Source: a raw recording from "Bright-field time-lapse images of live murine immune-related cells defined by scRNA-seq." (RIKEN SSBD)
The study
The depositors filmed single live mouse cells in bright field, then isolated each with an automated cell picker and profiled it by single-cell RNA sequencing, which gave its type. One set covers three cell lines; the other covers primary peripheral blood mononuclear cells (CD4+ T, CD8+ T and B cells).

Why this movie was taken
It is one of many single-cell recordings pairing label-free images with a sequencing-defined type; it was not chosen for any event and may be uneventful. It shows one primary blood CD4+ T cell. Greyscale transmitted light, Nikon Ti2-E inverted microscope, 20x objective, one focal plane; there is no reporter, and brightness is optical contrast that depends on focus. 30 frames, 1 min apart, 0 to 29 min. The field is a 32 x 32 µm crop, enlarged 4x (bicubic) from 100 x 100 pixels (0.08 µm per pixel as shown), so fine detail is limited. The crop appears to be re-centred on the cell in each frame (inferred), so travel cannot be read. Contrast is fixed; no frames were dropped or averaged. No treatment or control is recorded; medium, temperature and substrate are unknown.

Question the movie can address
What do the cell's outline, size, internal texture and surroundings look like over 29 min, and does any of it change?

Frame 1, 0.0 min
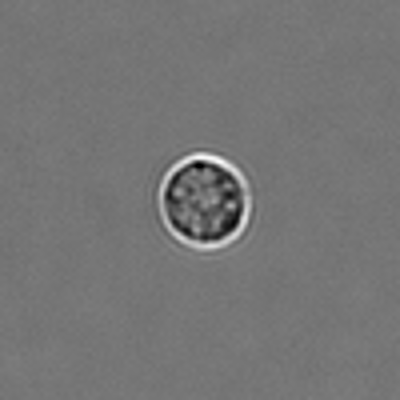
A single CD4+ T cell from mouse blood is resting as a compact, near-spherical cell, rounded by cortical tension with no visible adhesion or polarity pulling it out of shape. It measures about 7 µm across at the crest of its bright refractive rim and about 7.5 µm with the rim's outer flank, a size typical of a small, unactivated lymphocyte. In such cells a condensed nucleus fills most of the volume, leaving a thin shell of cytoplasm with a few mitochondria and other organelles beneath an actin cortex and short microvilli. The mottled interior therefore probably combines clumped chromatin with organelles near the edge, but bright field in one focal plane cannot separate them.

Known from other work, resting leukocytes keep a symmetrical cortex until chemoattractants break that symmetry [PMC7073024]; T cells then polarise with a leading edge and uropod, or, on antigen, spread and later enlarge. Here no lamellipodium, uropod, bleb or neighbouring cell is visible, and the unbroken rim gives no sign of lysis or apoptotic fragmentation. Sequencing supplied the CD4+ identity, which this shape alone could not.

The recording asks whether the cell holds this state over 29 minutes or changes outline, size or texture. Re-centring hides migration, so shape must be the guide to motility.

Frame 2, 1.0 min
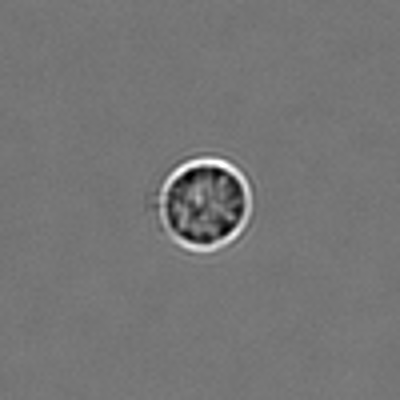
The T cell keeps its rounded, non-polarised state, with the same diameter of about 7 µm and the same slight departure from a circle, about 0.4 µm, so cortical tension still appears balanced around it. The interior, however, has changed: the bright spots and dark peripheral patches of the first frame no longer sit in the same places, and the dark patches are redistributed beneath the rim.

Clumped chromatin in a resting lymphocyte would not be expected to reorganise wholesale in one minute. More probably, a loosely attached cell has rolled or tumbled, bringing a different slice of nucleus and cytoplasm into the focal plane, with mitochondria and vesicles also shifting. A small focus change could contribute, and one frame per minute cannot separate these.

Faint streaks crossing one side of the rim could suggest fine surface projections, but they are near the limit of detail and may be compression artefacts, so they are not evidence of a protrusion.

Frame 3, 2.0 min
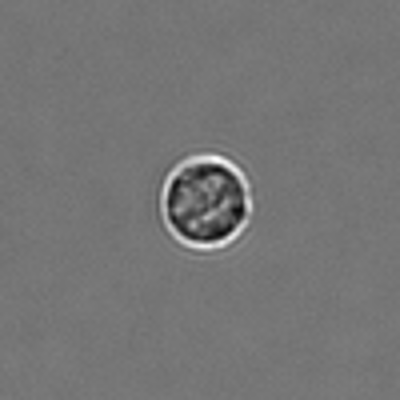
The T cell is still rounded and non-polarised at about 7 µm across, so its volume and overall cortical tension appear steady. One short stretch of its edge now looks different: the rim is thinner and slightly kinked outward, with a dark patch just inside. A small ruffle, a cluster of microvilli or an organelle pressed against the membrane could produce this. At well under 1 µm and in a single frame, it is not yet evidence of a bleb or a leading edge.

The interior has rearranged again, with an oblique bright band now crossing an area that was mottled a minute ago. A second wholesale change inside an almost unchanged outline fits continued rolling of a weakly attached cell, probably with some organelle movement; a focus shift remains possible. The streaks across the opposite rim have gone, so they mark no lasting projection.

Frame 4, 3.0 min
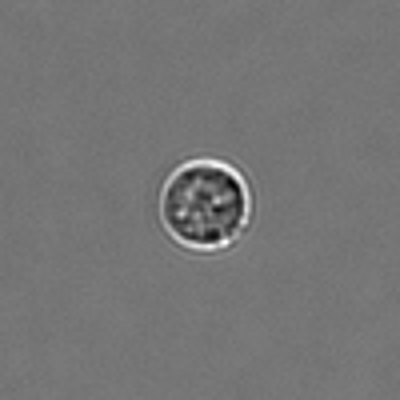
The T cell stays rounded and non-polarised at about 7 µm, but a short arc of its edge is now clearly irregular. The rim fades along about 1.5 µm, between two bright points just over 2 µm apart, with no outward bulge. A small ruffle or fold, a cluster of microvilli or an organelle just under the membrane could locally alter refraction this way. Rupture is unlikely, because the cell keeps its size and strong internal contrast.

The kink seen a minute ago lay only about 20-25° from the middle of this arc, and that stretch is smooth again. The same surface feature may have been carried round as the cell turned, or one irregularity may have relaxed while another formed. The interior loosely fits a clockwise turn of about 40°, which would bring the kink to the far end of the arc, but that match is too weak to rely on.

Inside, separate bright spots replace the oblique band, so that band was no lasting structure in this focal plane. Tumbling, organelle movement and focus remain unresolved.

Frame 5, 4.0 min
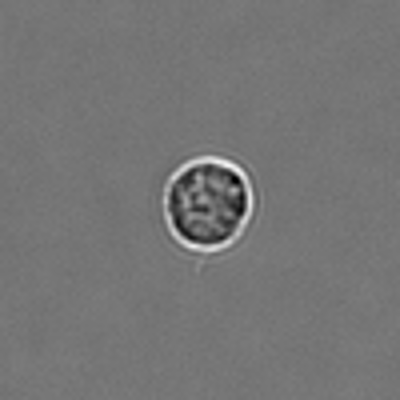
The T cell has lost some of its roundness, and a thin, faint thread about 1.5-2 µm long now extends outward beside its edge. The cell is slightly longer along the thread's axis, by well under 1 µm, with a flattened side and a subtle corner. Mild, uneven cortical contraction could do this, though a tilted cell could look similar. There is still no broad leading edge or uropod.

The thread could be a filopodium-like protrusion, a membrane tether or a retraction fibre; a tether or fibre would imply that the cell is touching the substrate. Its junction with the rim is not resolved, so an adhering strand of debris is possible, and one frame cannot show whether it was extended or rotated into focus.

The irregular arc has closed into a continuous rim, supporting a transient fold or out-of-plane feature rather than rupture. It lay roughly 50° from the thread, so no link is established. The interior has rearranged again, leaving tumbling, organelle movement and focus unresolved.

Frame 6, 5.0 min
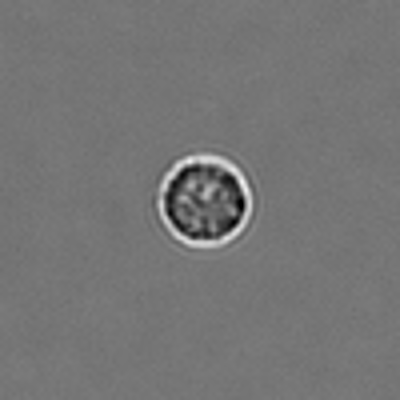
The T cell has turned almost as a unit, by roughly 45° clockwise in the image plane, and has become rounder. A dark patch and its adjoining bright spot have moved together around the periphery, while the central dark bar has tilted by a similar angle and nearby bright spots keep roughly the same arrangement. For this interval, whole-body rotation explains the texture change better than independent organelle movement or refocusing, so chromatin and organelles need not have rearranged much.

Such free turning suggests that the cell is not firmly adhered. By estimate, Brownian rotation in a water-like medium would turn a cell this size by tens of degrees per minute, so neither crawling nor active torque is required; medium flow could also contribute.

The thread is absent, including where a 45° turn would have carried it. It may have retracted, detached or swung out of focus, and adhering debris remains possible. With the slight elongation largely gone too, the cell shows no sustained polarisation.

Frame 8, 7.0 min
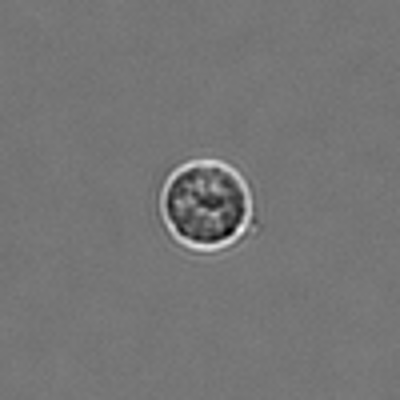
The T cell keeps turning in the same clockwise sense as before but more slowly, by about 20° in each of these two minutes. In the first minute the whole texture turns as a unit. In the second, the dark patch beneath the rim and other peripheral features still move round by about 20°, but the centre no longer follows clearly. Much of the texture change therefore again reflects rotation, not organelle traffic. Three same-direction turns could indicate weak flow or a contact torque, but Brownian rotation would produce such a run by chance about one time in four.

By 7 minutes a stronger dark bar crosses the centre and peripheral contrast is softer, which rotation in the image plane does not explain. Tilting, a small focus change or some organelle movement could contribute.

A tiny speck now lies about 0.5 µm outside the rim. It could be the tip of a fine protrusion, a released vesicle or drifting debris; no connection to the cell is resolved. The cell remains round and about 7 µm across, so it has neither spread nor polarised.

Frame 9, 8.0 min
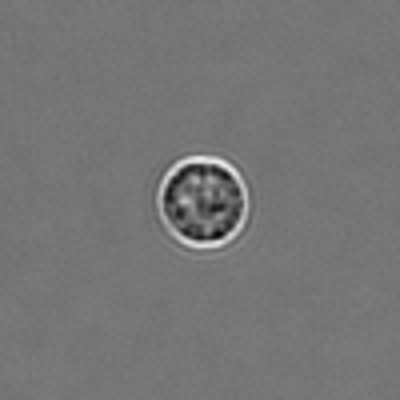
The T cell stays round, about 7 µm across, and goes on turning clockwise, by about another 20°. The dark patch beneath the rim moves round with this turn. The view now also resembles the one at 4 minutes rotated by about 105°, close to the sum of the four separate turns. Structures that persist through such a turn were carried by the cell, so chromatin and organelles need not have rearranged much.

In-plane turning does not explain everything. Most of the match lies in the outer part of the cell. The central dark bar has shortened and moved off-centre, and the pair of bright spots on the opposite side has barely shifted. The cell has probably tilted slightly as well, exposing another slice of nucleus and cytoplasm. Darker patches also line more of the periphery, so a small focus change or organelle movement could contribute.

The speck outside the rim is gone, including where such a turn would have carried it. Drifting debris, a released vesicle or a fine tip that left the focal plane all remain possible, but it is not evidence of a lasting protrusion. The smooth, unbroken rim still shows neither spreading nor polarisation.

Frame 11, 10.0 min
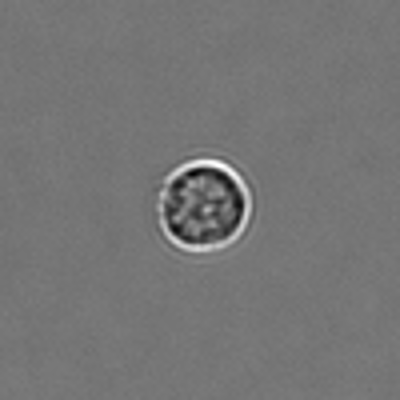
The T cell keeps its rounded form and diameter of about 7 µm, but by 10 minutes one side of its surface has become uneven. The outline was still smooth at 9 minutes; a minute later the rim is dimmer and finely notched along roughly 3 µm, a longer stretch than the irregular arc at 3 minutes. A cluster of microvilli or small membrane folds, formed by local actin remodelling or rolled into the focal plane, could scatter light this way. The fine teeth are near the resolution limit, so compression could exaggerate them. No bulge extends outward as a bleb or leading edge would.

The cell is still turning clockwise, by about 40° to 9 minutes and, less certainly, about 30° more to 10. The 9-minute periphery matches that at 6 minutes turned by about 85°, the sum of the separate steps. The centre follows less well, which fits some tilting, though organelle movement and focus remain possible. The cell has thus come round by roughly half a turn since 4 minutes. A run this long hints at weak flow or a contact torque, but chance is not excluded.

A darker crescent now lines the edge opposite the uneven patch. That asymmetry could reflect an off-centre nucleus or a tilted cell; in one frame, without elongation, it does not establish polarisation.

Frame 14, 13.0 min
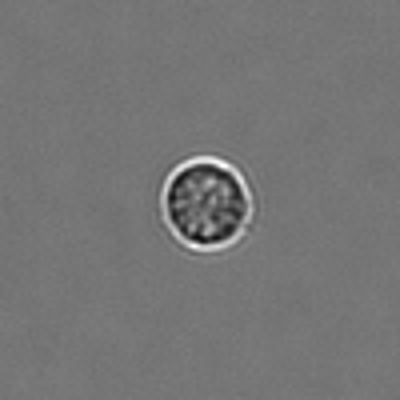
The T cell remains rounded and non-polarised at about 7 µm, and its surface irregularities are still transient. The uneven stretch seen at 10 minutes has smoothed a minute later, while the rim thins on the opposite side. By 13 minutes a small gap, about 0.5 µm across, breaks the edge on that side, with a faint fleck beside it. A membrane fold, a cluster of microvilli or adhering debris could do this. Rupture is unlikely, because size and internal contrast hold.

The interior partly returns to an earlier pattern. At 12 minutes, paired dark patches, a near-central bright spot and an opposite dark crescent resemble the 10-minute view, whereas a roughly radial mottling appears at 11 and again at 13. Structures that reappear have probably persisted, with the cell rocking or the focal plane shifting between views. This weakens wholesale chromatin or organelle rearrangement as an explanation, though the match is imperfect. The slight lengthening by 13 minutes, under 0.5 µm, is too small and brief to indicate polarisation.

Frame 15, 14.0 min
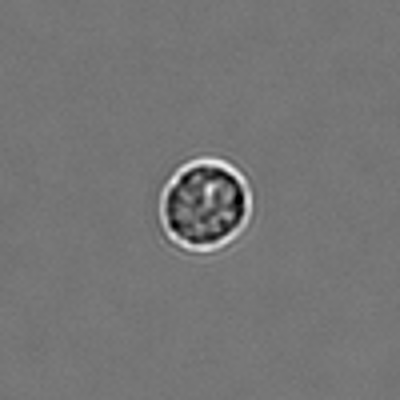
The T cell's small edge gap has closed within a minute, leaving a continuous rim at about the same size. That favours a passing membrane fold, microvillus cluster or adhering fleck over damage, because a ruptured cell would be expected to lose contrast and here the internal contrast is, if anything, stronger. The outline is now slightly flattened on two opposite sides, with a faint kink on one. Mild uneven cortical tension or a tilted cell could produce this, but neither a leading edge nor a uropod has formed.

Inside, the roughly radial mottling has given way to a bright off-centre streak and a compact, very dark patch beneath the rim. This patch may be one seen nearer the gap at 13 minutes, carried round by about 50°, but the rest of the texture does not clearly follow. The cell has therefore probably tilted or rolled again, although organelle movement or a small focus shift could also sharpen these features.

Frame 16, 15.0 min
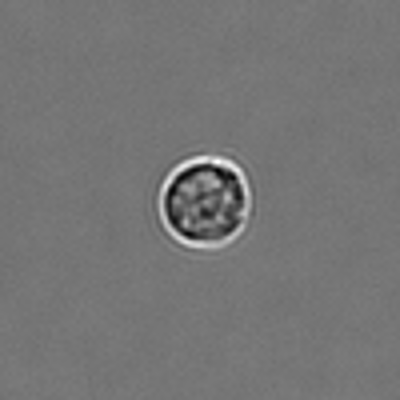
The T cell has regained a rounder outline at an unchanged diameter of about 7 µm, so the flattened sides of a minute ago were brief and fit a passing tilt or uneven cortical tension, not the start of polarisation. One side of the edge is now slightly straighter. There, a bright fleck well under 1 µm across interrupts the dark band beneath the rim and appears to merge with it. A small membrane fold, a microvillus cluster or a vesicle against the membrane could do this; nothing bulges outward.

Inside, the off-centre bright streak has gone, the compact dark patch has lost its strong contrast, and a dark spot now lies near the centre. A smoother dark crescent lines the opposite edge. No single in-plane rotation matches these changes, so the cell has probably rolled or tilted again, with focus or organelle movement still possible. Halfway through the recording, the cell shows no sustained spreading, swelling or fragmentation.

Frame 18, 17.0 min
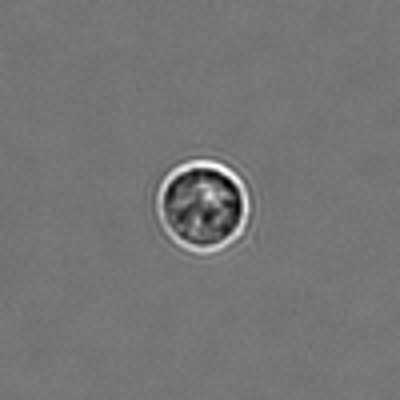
The T cell briefly lengthens and then rounds up again, remaining about 7 µm across and non-polarised. At 16 minutes it is oval by about 0.65 µm, its clearest departure from a circle so far, with one side flattened. By 17 minutes its outline is nearly circular, so a passing tilt or uneven cortical tension fits better than the start of a uropod. The fleck at the edge disappears after 15 minutes and the rim closes smoothly, as with earlier surface irregularities.

From 15 to 16 minutes the interior holds its orientation, with bright spots and central mottling in much the same places, so the cell lengthened without turning measurably. That makes a real, mild deformation somewhat more likely than a roll. A minute later, coarser patches replace the texture, with a bright spot beside a dark one near the centre, and no in-plane turn relates the two views. Tilting, focus and organelle movement could each contribute.

A very faint streak, about 1 µm long, now lies just outside the rim. It could be a fine protrusion, a tether or debris; its attachment is unresolved, and nothing links it to the 4-minute thread.

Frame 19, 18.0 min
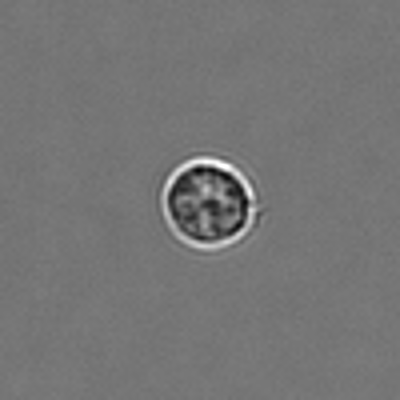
The T cell keeps its round, non-polarised form at about 7 µm, but one small site on its surface now carries a clearer external feature. A forked or hooked fleck, roughly 1 µm long, sits just outside the rim, which is dimmed and notched over about 0.5 µm beside it. This could be a filopodium-like protrusion, a membrane tether or debris stuck to the cell. The local change in the rim makes contact more likely than for the faint streak a minute ago, but the junction is unresolved. No broad bulge suggests a bleb or leading edge, and the intact internal contrast argues against rupture.

The cell has turned as a unit by about 20° counterclockwise: a bright spot, a central dark patch and a lower bright streak keep their order and move round together, at the centre and near the edge alike. The fleck lies about 25° counterclockwise from the earlier streak, nearly the same turn. They are therefore probably one structure attached to the cell and carried round with it, now better in focus, although a separate feature or drifting debris is not excluded. The agreement of centre and edge also means that chromatin and organelles hardly rearranged in this minute.

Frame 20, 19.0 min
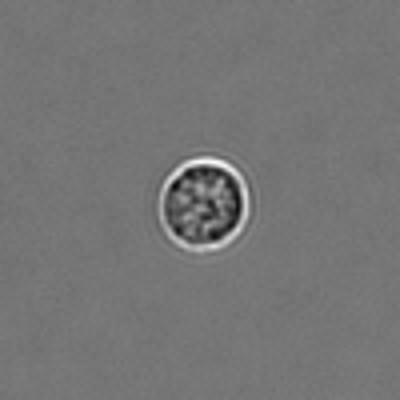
The T cell has lost its external fleck within a minute, and the dimmed, notched rim beside it has closed into a continuous edge. Over the same minute the cell turned back, by about 40° clockwise, with the central texture moving round as a unit. The fleck is missing both from its old site and from where that turn would have carried it. Because much of the same slice of interior is still in view, a large roll is unlikely to be what hid it. A filopodium could retract 1 µm in this time, but a tether could also break, or attached debris could come loose.

The side that carried the fleck is now slightly straighter. The cell is out of round by about 0.4 µm, no more than a minute ago, though its long axis has changed direction. A tilt or uneven cortical tension could do this, as in earlier brief ovals; no leading edge or uropod has formed.

Finer mottling and a hooked dark patch near the centre overlie the turned pattern, while a dark crescent persists beneath the straighter side. A slight tilt, focus or organelle movement could account for this remainder.

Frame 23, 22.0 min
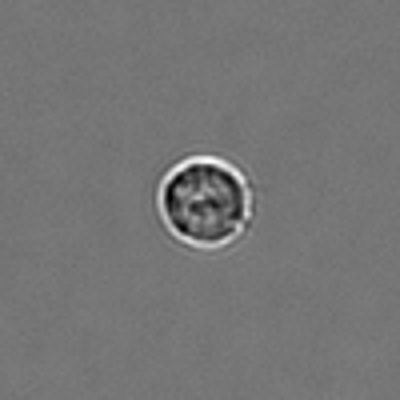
The T cell stays round and non-polarised at about 7 µm, but its surface becomes uneven again, and it does so abruptly. The slight elongation at 19 minutes eases by 20, and the rim is continuous through 21 minutes. A minute later, about 3 µm of it is thinner and beaded, ending in a notch about 0.5 µm wide with a bright fleck set into it. This resembles the irregular stretch at 10 minutes. Membrane folds or clustered microvilli, either formed by cortical actin or rolled into focus, could produce it, as could adhering debris. The rim curves normally on both sides and internal contrast holds, so a bleb or rupture is unlikely.

The cell meanwhile rocks in the image plane. From 19 to 20 minutes its centre hardly turns, and the 20-minute view is still recognisable as that at 17 minutes turned by about 15°. By 21 minutes it has turned about 45° counterclockwise, and by 22 it has probably come back by 15-20°. Turning to and fro fits a loosely held cell jostled passively better than a steady torque. The texture also changes in ways rotation does not explain, so some tilting, which could have exposed the uneven surface, organelle movement or a focus shift remains possible.

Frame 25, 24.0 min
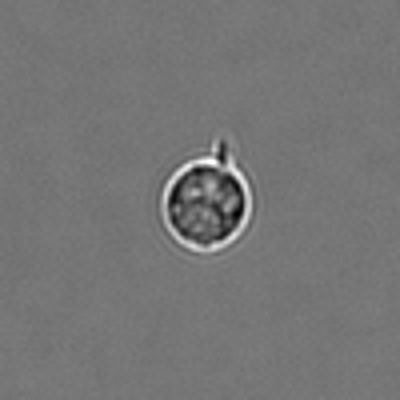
The T cell now carries the clearest surface projection so far, a stub about 1.5-2 µm long standing almost straight out from its edge at 24 minutes. Its dark core reaches and interrupts the rim, which flares at the base, so direct contact is better supported than for the earlier thread and fleck. A short actin-based protrusion or a membrane tether could look like this, but so could an attached particle, such as a platelet seen edge-on. The cell body stays near 7 µm and round, which argues against general polarisation.

The uneven edge from 22 minutes persists at 23, dim and beaded, then is smooth at 24 while the stub appears roughly 75-80° counterclockwise. Rolling may have brought one attached structure into profile, or the stub may have formed within the minute. The interior does not follow a matching in-plane turn, so neither is established. The earlier flecks may likewise be glimpses of one lasting structure.

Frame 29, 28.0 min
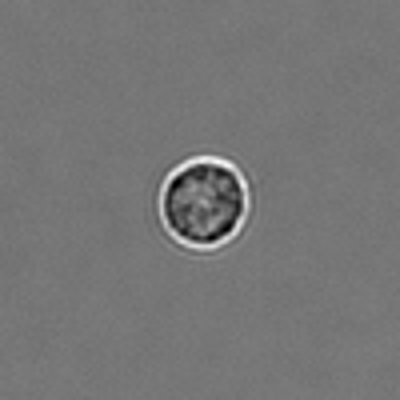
The T cell shows its surface projection only intermittently. The stub has gone by 25 minutes, leaving a small kink in the rim roughly 30° clockwise of where it stood. At 26 minutes a fainter dark projection, just over 1 µm long, breaks the rim almost opposite that kink, about 130° counterclockwise from the stub, with a still fainter spur about 30° beyond it. By 27 minutes both have gone and the edge is continuous.

The interior now supplies landmarks. The 25-minute view closely matches that at 22 minutes turned by 67° clockwise, and the 27-minute view matches that at 24 turned by only 12°. Internal structures therefore persisted while the cell rocked away and back. At 27 minutes the cell has nearly regained the orientation in which the stub stood in profile, yet the rim there is smooth. Rolling out of focus alone would not explain that; the stub had more probably retracted, detached or folded against the cell. One attached particle that shifted on the surface, separate short actin protrusions or tethers, or passing debris could account for the 26-minute projection.

From 27 to 28 minutes the cell turns about 50° counterclockwise. The slight oval at 27 minutes, about 0.5 µm, eases by 28. At about 7 µm and intact, the cell has still not spread, polarised or fragmented.

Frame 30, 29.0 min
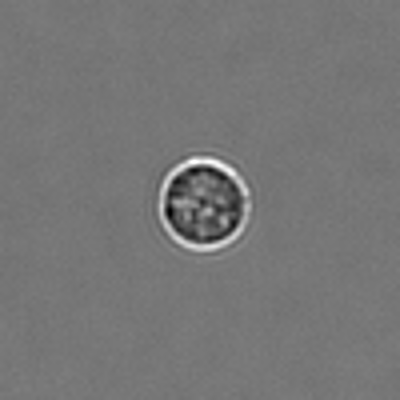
The T cell ends the recording as it began, rounded and non-polarised at about 7 µm, with another small surface irregularity. Over roughly 1 µm its rim dims and is slightly offset outward, beginning at a narrow notch, where it was continuous a minute ago. A membrane fold, microvillus cluster or the base of an attached structure seen obliquely could do this. No stub extends from it, and no later frame can show whether it persists.

Inside, separate bright spots around a dark centre replace softer mottling, and the thick dark crescent beneath one edge has thinned. No shared in-plane turn is evident, so tilting remains the likeliest cause, with organelle movement or focus possible.

Across 29 minutes, texture and surface details changed repeatedly while size and overall shape held. This fits a quiescent, loosely held lymphocyte, with no sustained spreading, swelling or fragmentation. Shape alone establishes neither its activation state nor its CD4+ identity.

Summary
A small CD4+ T cell from blood, probably quiescent, stays rounded under cortical tension because nothing visibly engages the actin and adhesion machinery that would polarise or spread it. It measures about 7 µm at 0 min and again at 29 min, with only brief ovals of about 0.4-0.65 µm (such as 4, 14, 16 and 27 min).

Its interior, probably clumped chromatin plus peripheral organelles, changes appearance almost every minute, and much of this is the whole cell turning. It turns clockwise by about 45°, then 20° per minute, then 40°, to about 150° between 4 and 9 min. It rocks from 17 to 20 min (20° counterclockwise, 40° back), then turns about 45° counterclockwise by 21. Views also recur: 25 min resembles 22, and 27 resembles 24, so internal structures persist for minutes. Intervals without a shared in-plane turn fit tilting or rolling, with organelle movement or small focus shifts possible.

The surface is intermittently irregular: notches or uneven rim at 3, 10, 13, 22–23 and 29 min, and thread-, fleck- or stub-like features at 4, 18, 24 and 26 min. Each is brief. No leading edge, uropod, bleb, division or lysis appears.

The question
The movie answers this partly. Outline and size are clear: the cell remains near-spherical and about 7 µm across, as 0, 5, 13, 19 and 29 min show. Texture clearly changes; rotation explains much of it at 4–10, 17–21 and 27–28 min, while a single focal plane and one-minute sampling leave other intervals ambiguous. The rim changes locally, with a gap at 13 min and an offset at 29 min, against smooth edges at 5 and 19 min. The surroundings stay empty of other cells, apart from small features at or near the edge. Re-centring prevents any reading of migration, and shape reveals neither activation state nor CD4+ identity.

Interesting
1. The cell turns and rocks as a body, whereas a CD8+ T cell filmed in the same study keeps its internal pattern within a few degrees from minute to minute. This suggests weak adhesion. The 4–9 min run hints at flow or torque, but the later reversals fit Brownian jostling. Confidence is high for rotation, low for its cause. Faster z-stacks, with fixed cells and passive beads as controls, would separate passive turning from active torque.

2. A stub 1.5–2 µm long contacts the rim at 24 min, and a fainter projection appears at 26 min, about 130° away. At 27 min the cell is nearly back in its 24-min orientation, yet the stub is absent, so it probably retracted, detached or folded flat. It is long for a T-cell microvillus, typically 0.1–0.2 µm [PMC5821895], leaving a longer protrusion, tether or attached platelet. Confidence is moderate for contact and loss, low for identity. CD41, membrane and actin labels in 3D would test this.

3. Uneven rim about 3 µm long appears at 10 and 22–23 min, then smooths within a minute or two. T-cell microvilli grow and shrink intermittently [PMC12318239], so clusters or folds may have been remodelled or rolled into view. Confidence is low, because detail is near the resolution limit, and edge marks favour one side of the field here and in another CD4+ recording, so uneven optics may contribute. Fast, high-resolution membrane and actin imaging, with and without latrunculin, would help.

